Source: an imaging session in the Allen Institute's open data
# Inhibitory cells in a novice mouse's visual cortex keep track of where the stripes fall

Turn a pattern of stripes upside down and its orientation stays the same. Only the placing of the light and dark bars can differ. The mouse in this session never needed to notice that difference, yet two thirds of the inhibitory neurons followed in one patch of its primary visual cortex did. In the deeper part of the patch, the highest and lowest levels of sustained inhibitory activity came from two gratings of the same orientation.

The session also contains an unplanned experiment. After 24 minutes the mouse all but stopped working, and the gratings went on changing. Her inhibitory cells kept reporting them, at roughly four fifths of their former strength.

## The circuit and the task

Inhibitory neurons release GABA and set how strongly, and when, their neighbours can fire. Other work divides them into a few families. Parvalbumin cells inhibit the cell bodies of excitatory neurons, somatostatin cells inhibit their dendrites, and VIP cells mainly inhibit other inhibitory cells. Layer 1, at the surface, has further types of its own. Many inhibitory cells respond to all orientations, apparently because they pool input from nearby excitatory cells with mixed preferences (Kerlin and colleagues, 2010).

Here a three-month-old female mouse expressed the calcium indicator jGCaMP8s in inhibitory neurons of all families, so no cell's family is known. Eight planes, each 400 µm square, were imaged about 11 times a second at depths from 40 to 320 µm. This spans roughly layer 1 to the bottom of layer 2/3. The account rests on 400 cells that stayed reasonably in focus for the hour, after probable double sightings in different planes were removed. Of these, 88 are called upper (40–120 µm) and 219 deep (240–320 µm), and the rest lie between. Activity is given as percent fluorescence above a cell's baseline, and differences as percentage points.

The mouse was at the first stage of learning to detect visual changes. In this stage a stationary grating fills the screen without interruption (Garrett and colleagues, 2020). Every so often it switches to the perpendicular orientation, and a lick within a second earns water. Licking too early postpones the switch. There were 289 changes, 22 of which came with a free drop, and each grating stayed for between 7 and 73 seconds.

The gratings came at four angles. Those at 0° and 180° share one orientation, and those at 90° and 270° share the other. I call the members of each pair twins. The published protocol centres an edge between light and dark on the screen (Groblewski and colleagues, 2020), so twins should have their light and dark bars swapped. The pictures themselves were not available, so this remains an inference.

## Deep cells hold different levels for twin gratings

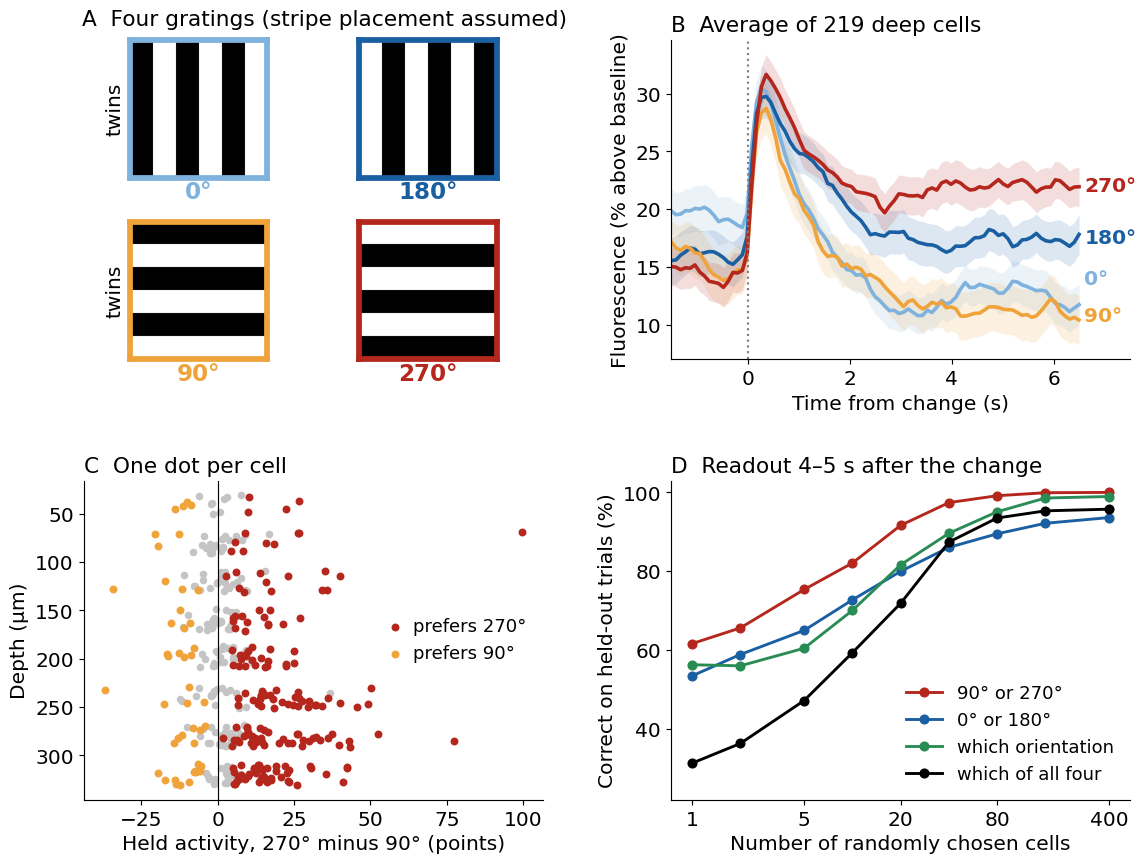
A change set off a brief burst in 353 of the 400 cells and suppressed only six. The average signal was halfway up within about 70 milliseconds, peaked at 12 points after 0.3 seconds, and had halved by 0.9 seconds. Sham changes, in which the grating stayed put, gave 0.2 points. The median burst was more than twice as large in deep cells as in upper cells, at 11 points against 5. The surrounding mesh of inhibitory axons and dendrites, the neuropil, burst too, but three quarters of the cells remained excited after its signal was fully subtracted.

After the burst, the cells settled at a level that depended on the picture (panel B; shading shows standard errors). From 3 to 6.5 seconds after a change, deep cells averaged 22% above baseline for the 270° grating and 11% for its twin at 90°. The other two gratings fell between, at 17% and 12%. In fluorescence the gap took about three seconds to open. Firing estimated from that fluorescence showed the full gap within the first half second, so the delay probably reflects the slow calcium signal rather than a slow circuit.

In all, 270 cells distinguished at least one pair of twins. The 90° and 270° pair was separated by 231 cells and the other pair by 111, whereas 129 cells distinguished the two orientations. The typical cell's difference between 90° and 270° was 8.5 points. For the other twins, and for orientation, it was under 4. Preferences were also lopsided: 124 deep cells favoured 270° and only 25 favoured 90° (panel C). The average bias was 2 points at a depth of 40 µm and peaked at 13 points at 240 µm.

Movement does not explain this. In 158 trials with no licking and almost no wheel movement, deep cells still held 16% against 5%. Each cell's preference between 90° and 270° was nearly the same before and after the mouse quit (correlation 0.88). Stray light from the screen would not be expected to build over seconds, or to push neighbouring cells in opposite directions.

The neuropil shared the bias towards 270°. When everything a cell had in common with its neuropil was removed, 269 cells still distinguished twins, but the deep majority shrank to 87 against 51. The selectivity of single cells is therefore more secure than the exact size of their common bias.

A likely explanation is that this small patch of cortex views a small part of the screen, so it matters whether a bright bar, a dark bar or an edge lands there. Mouse visual cortex contains local domains dominated by responses to either light or dark (Tring and colleagues, 2022). Pooling over neighbours would average away their varied orientation preferences but preserve a shared preference for light or dark. Deep cells, nearer the main input from the thalamus, might inherit it most directly. If so, another patch could well favour 90°.

## A few dozen cells identify the picture long after it appears

Four to five seconds after a change, five randomly chosen cells were enough to tell 90° from 270° on 75% of held-out trials. Twenty cells reached 92% and forty reached 97% (panel D). The other twins were harder, at about 85% with forty cells. Naming the grating out of all four, where chance is 25%, succeeded 72% of the time with twenty cells, 87% with forty and 96% with all 400. Detecting that a change had just occurred took similar numbers, with forty cells reaching 91%.

The pattern across cells outlasted the burst by a long way. Of 31 gratings that stayed on the screen beyond 20 seconds, mostly because the mouse kept licking, 30 were still correctly identified at that point. The cells' average level was less dependable: beyond seven seconds the deep bias was 5 to 7 points and, with fewer trials, no longer statistically clear.

Orientation could also be read, at 90% from forty cells, provided the readout had seen all four pictures. A readout that learned orientation from one grating of each pair scored only 51% on their twins. Sustained inhibitory activity here behaves like a signature of each particular image, with no dominant signal for orientation as such. Stationary images usually lose their effect as neurons adapt, and small eye movements may be what kept this signature fresh.

## The burst follows the change in light

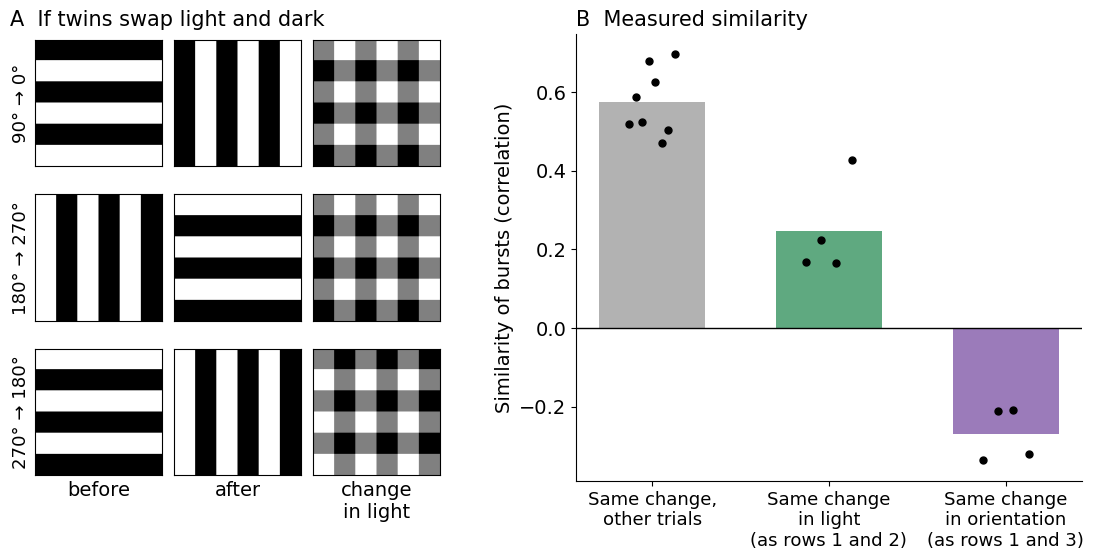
The twins allow a test of what the burst is about. If they do swap light and dark, then going from 90° to 0° brightens and darkens exactly the same parts of the screen as going from 180° to 270°, although the two changes end at opposite orientations. Going from 270° to 180° repeats the first change in orientation but reverses the change in light (panel A).

The cells sided with the light. Once the burst common to all changes was set aside, the patterns for changes with matching light correlated at +0.25. Those with matching orientations correlated at −0.27, and the signs held for all four pairings of each kind (panel B). A readout that learned the new orientation from the bursts between two gratings was right only 8% of the time on the bursts between their twins. It was reliably wrong, as cells responding to local brightening and dimming would make it.

Each burst is measured from the level held for the previous grating, so the fading of that old calcium signal contributes to the result. It does not account for it. With estimated firing in place of fluorescence, the correlations were +0.11 and −0.31 and the readout scored 17%, and much the same held when the earlier level was not subtracted. Light cannot be the whole story either, since repeats of the very same change correlated more strongly, at 0.58. The probable source is the pair of pathways from the retina that signal increases and decreases in light, whose distinction apparently survives in these inhibitory cells.

The departed picture also left a trace. Five to six and a half seconds after a change, the cells revealed which twin had come before on 81% of trials, where chance is 50%. Estimated firing gave only about 60%, so some of this trace may be lingering calcium. The remainder could be adaptation, akin to an afterimage.

## The cells keep reporting after the mouse quits

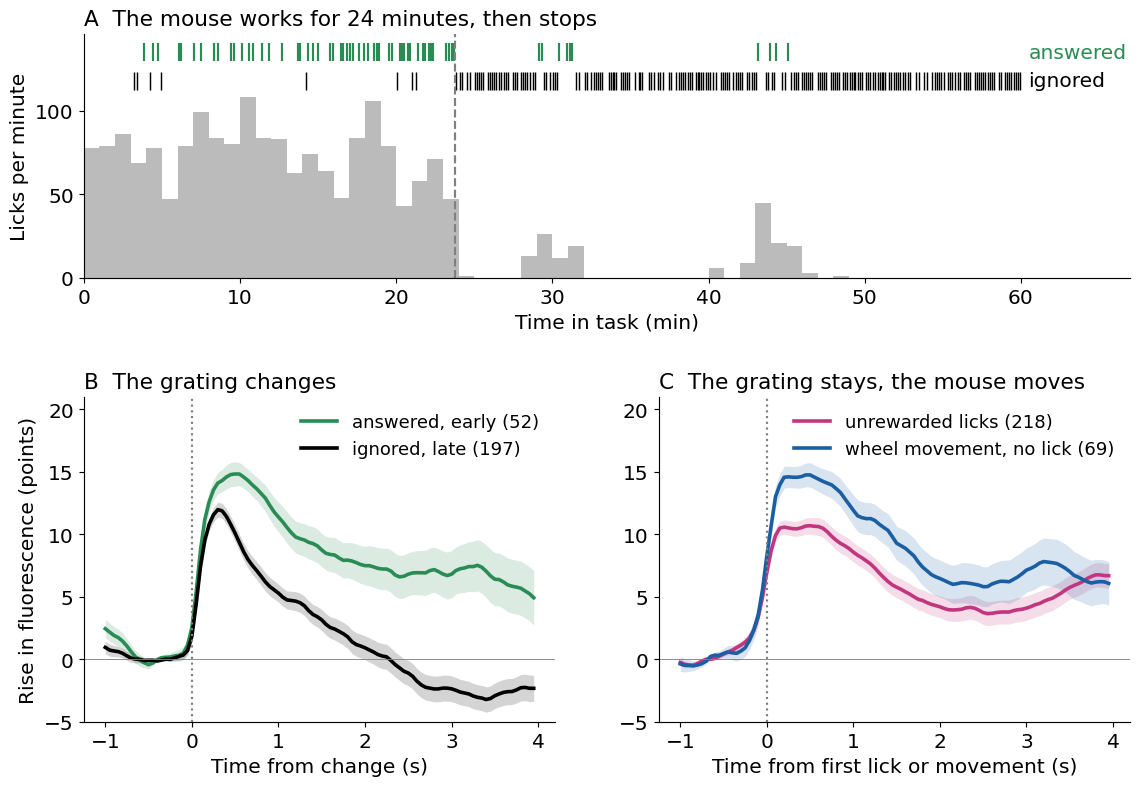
For the first 24 minutes the mouse was eager and imprecise. She spoiled 328 of 401 trials by licking early. Leaving free drops aside, she also answered 52 of 60 changes (87%), with a median delay of 0.46 seconds. Her habit of licking would have caught about 46% by luck, so she was using the screen. Then, having received about half a millilitre of water, she answered only 10 of the remaining 207 changes (panel A). She also left 15 of 17 free drops untouched for at least three seconds, which suggests that she was no longer thirsty.

The inhibitory cells changed far less than her behaviour. In the first quarter second, before most licks, the burst was 9.8 points for changes she answered early on and 8.3 points for those she later ignored (panel B). The later burst was 85% of the earlier one, with a confidence interval of 70% to 104%, and 72% in estimated firing. This modest loss could reflect passing time or drifting focus as well as motivation. The same cells carried the burst in both periods (correlation 0.89). A readout of the four gratings learned while she worked was still 88% correct after she quit.

The large difference came later. Two to four seconds after an answered change, activity remained 7 points up, while after an ignored change it had dipped 2 points below its starting level. That is when she was drinking and moving, so the difference need not reflect a decision. VIP cells are known to respond to rewards across the cortex (Szadai and colleagues, 2022), but this task cannot separate reward from the actions that go with it. Since the changes still reached these cells, her failure to respond probably arose further along, in circuits that link seeing to wanting water.

## The cells respond as much around a lick as to a new picture

The mouse's many premature licks show what the cells do when she acts and the grating stays the same. In 218 isolated, unrewarded bouts, 380 of the 400 cells became more active, and 335 still did with the neuropil signal fully subtracted. The average rise over the first 0.6 seconds was 10.5 points, against 11.0 for a real change. About two thirds of the rise was complete when her tongue first touched the spout (panel C), so it cannot be a reaction to the missing water.

Nor was it specific to licking. Each bout came with a jolt of the wheel, and 69 wheel movements with no lick produced a rise of 14 points in much the same cells (correlation 0.74). A shift of the brain under the microscope is an unlikely cause, since that should brighten some cells and dim others, and only six dimmed.

The cells could still tell the two kinds of event apart. Their responses to licks and to changes correlated at only 0.48, and the whole population distinguished a lick from a change 95% of the time. Unexpectedly, the lick response also carried a faint copy of the picture. Cells that responded especially well to the arrival of a given grating responded more to licks made in front of it (correlation 0.29, above all of 1,000 shuffles).

Movement may amplify whatever visual input a cell is receiving. Alternatively, the eyes may move with the body and sweep the stripes across the retina. Inhibitory cells are among the visual cortical neurons most often modulated by rapid eye movements (King and colleagues, 2023). No eye record was available to decide between these possibilities.

## Walking and visual change drive different cells hardest

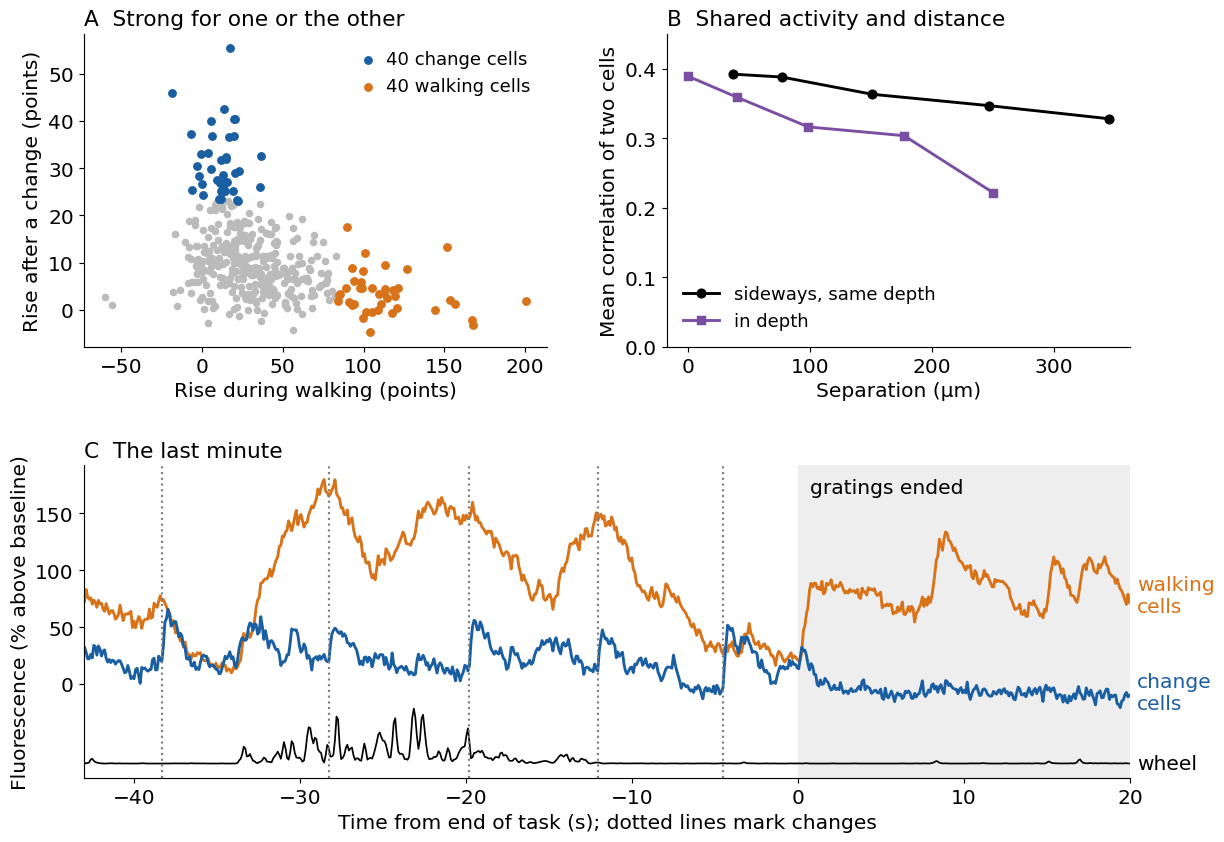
The mouse walked haltingly, at about 2 centimetres a second, and for only about 5% of the hour. Walking raised activity in 336 cells and lowered it in 17, with a median rise of 29 points. The more a cell responded to walking, the less it tended to respond to a change (rank correlation −0.42), and this held in the upper, middle and deep planes alike.

The cells formed a continuum with very different ends (panel A). The 40 strongest walking cells rose by a median of 107 points during walking and only 3 after a change. Thirty of them lay in the top 200 µm, and their activity was tightly shared, with a mean correlation of 0.70. The 40 strongest change cells rose by 29 points after a change and 13 during walking, and 28 of them were deep. No cell belonged to both groups.

When the gratings ended at the close of the session, the two groups parted (panel C). With the wheel almost still and no licking, the walking cells jumped from 30% to 80% above baseline. Their largest rise over any comparable still period during the task had been 22 points. The change cells fell from 22% to just below baseline and stayed there for the remaining 20 seconds.

The 20 seconds before the first grating offer a comparison. The change cells sat just below baseline then too, so their sustained activity seems to need a picture. The walking cells, however, rested at only 6% while she was still, against 14% in still moments of the task. The mere absence of a grating was therefore not enough to drive them. Their single jump at the end could be a rebound after an hour of gratings, or a surge of arousal when the picture vanished.

VIP cells are known to be driven by locomotion and suppressed by high-contrast gratings, while somatostatin cells prefer high contrast (Millman and colleagues, 2020). My guess is that many walking cells are VIP cells, and that the change cells include somatostatin and parvalbumin cells. Molecular identity does predict how inhibitory cells follow behavioural state (Bugeon and colleagues, 2022), but it was not available here.

## Depth separates cells more than sideways distance does

Much of the activity was shared. One common fluctuation accounted for 37% of the variance across the population, and the average pair of cells correlated at 0.32. Within a plane, neighbours correlated at 0.39 and cells 250 µm apart still correlated at 0.35. The same separation in depth brought the figure down to 0.22 (panel B). Part of that drop came from the few cells in the top plane, which correlated at only about 0.2 with deep cells. Cells at 80 and 280 µm still correlated at 0.29.

The contrast remained after allowing for gratings, licks and wheel movement, with values of 0.26 sideways and 0.16 in depth. It was also present while the mouse sat still. Inhibitory activity in this patch thus changes gradually with depth, and layer 1 stands furthest apart, probably because cell families and their inputs are arranged by layer. Neuropil signal shared within a plane may exaggerate the effect.

## What one session can and cannot say

These results describe one patch in one mouse on one day, so they cannot show what training has changed. The focus also drifted, and 150 further cells that faded or brightened markedly were set aside, including about two thirds of those in the top plane. Some faded at about the time the mouse quit and could easily be mistaken for cells that signal motivation, but their resting glow vanished too, as expected of a cell leaving the plane. Including all 150 left the deep twin difference unchanged.

Within those limits, inhibitory cells at this early stage of learning followed both the layout of light on the screen and the animal's own movements. Movement counted for more: the wheel and licking accounted for about a quarter of the average cell's fluctuations, and the gratings for about a tenth. Whether she was still working for water made comparatively little difference to the cells' first response to a change.

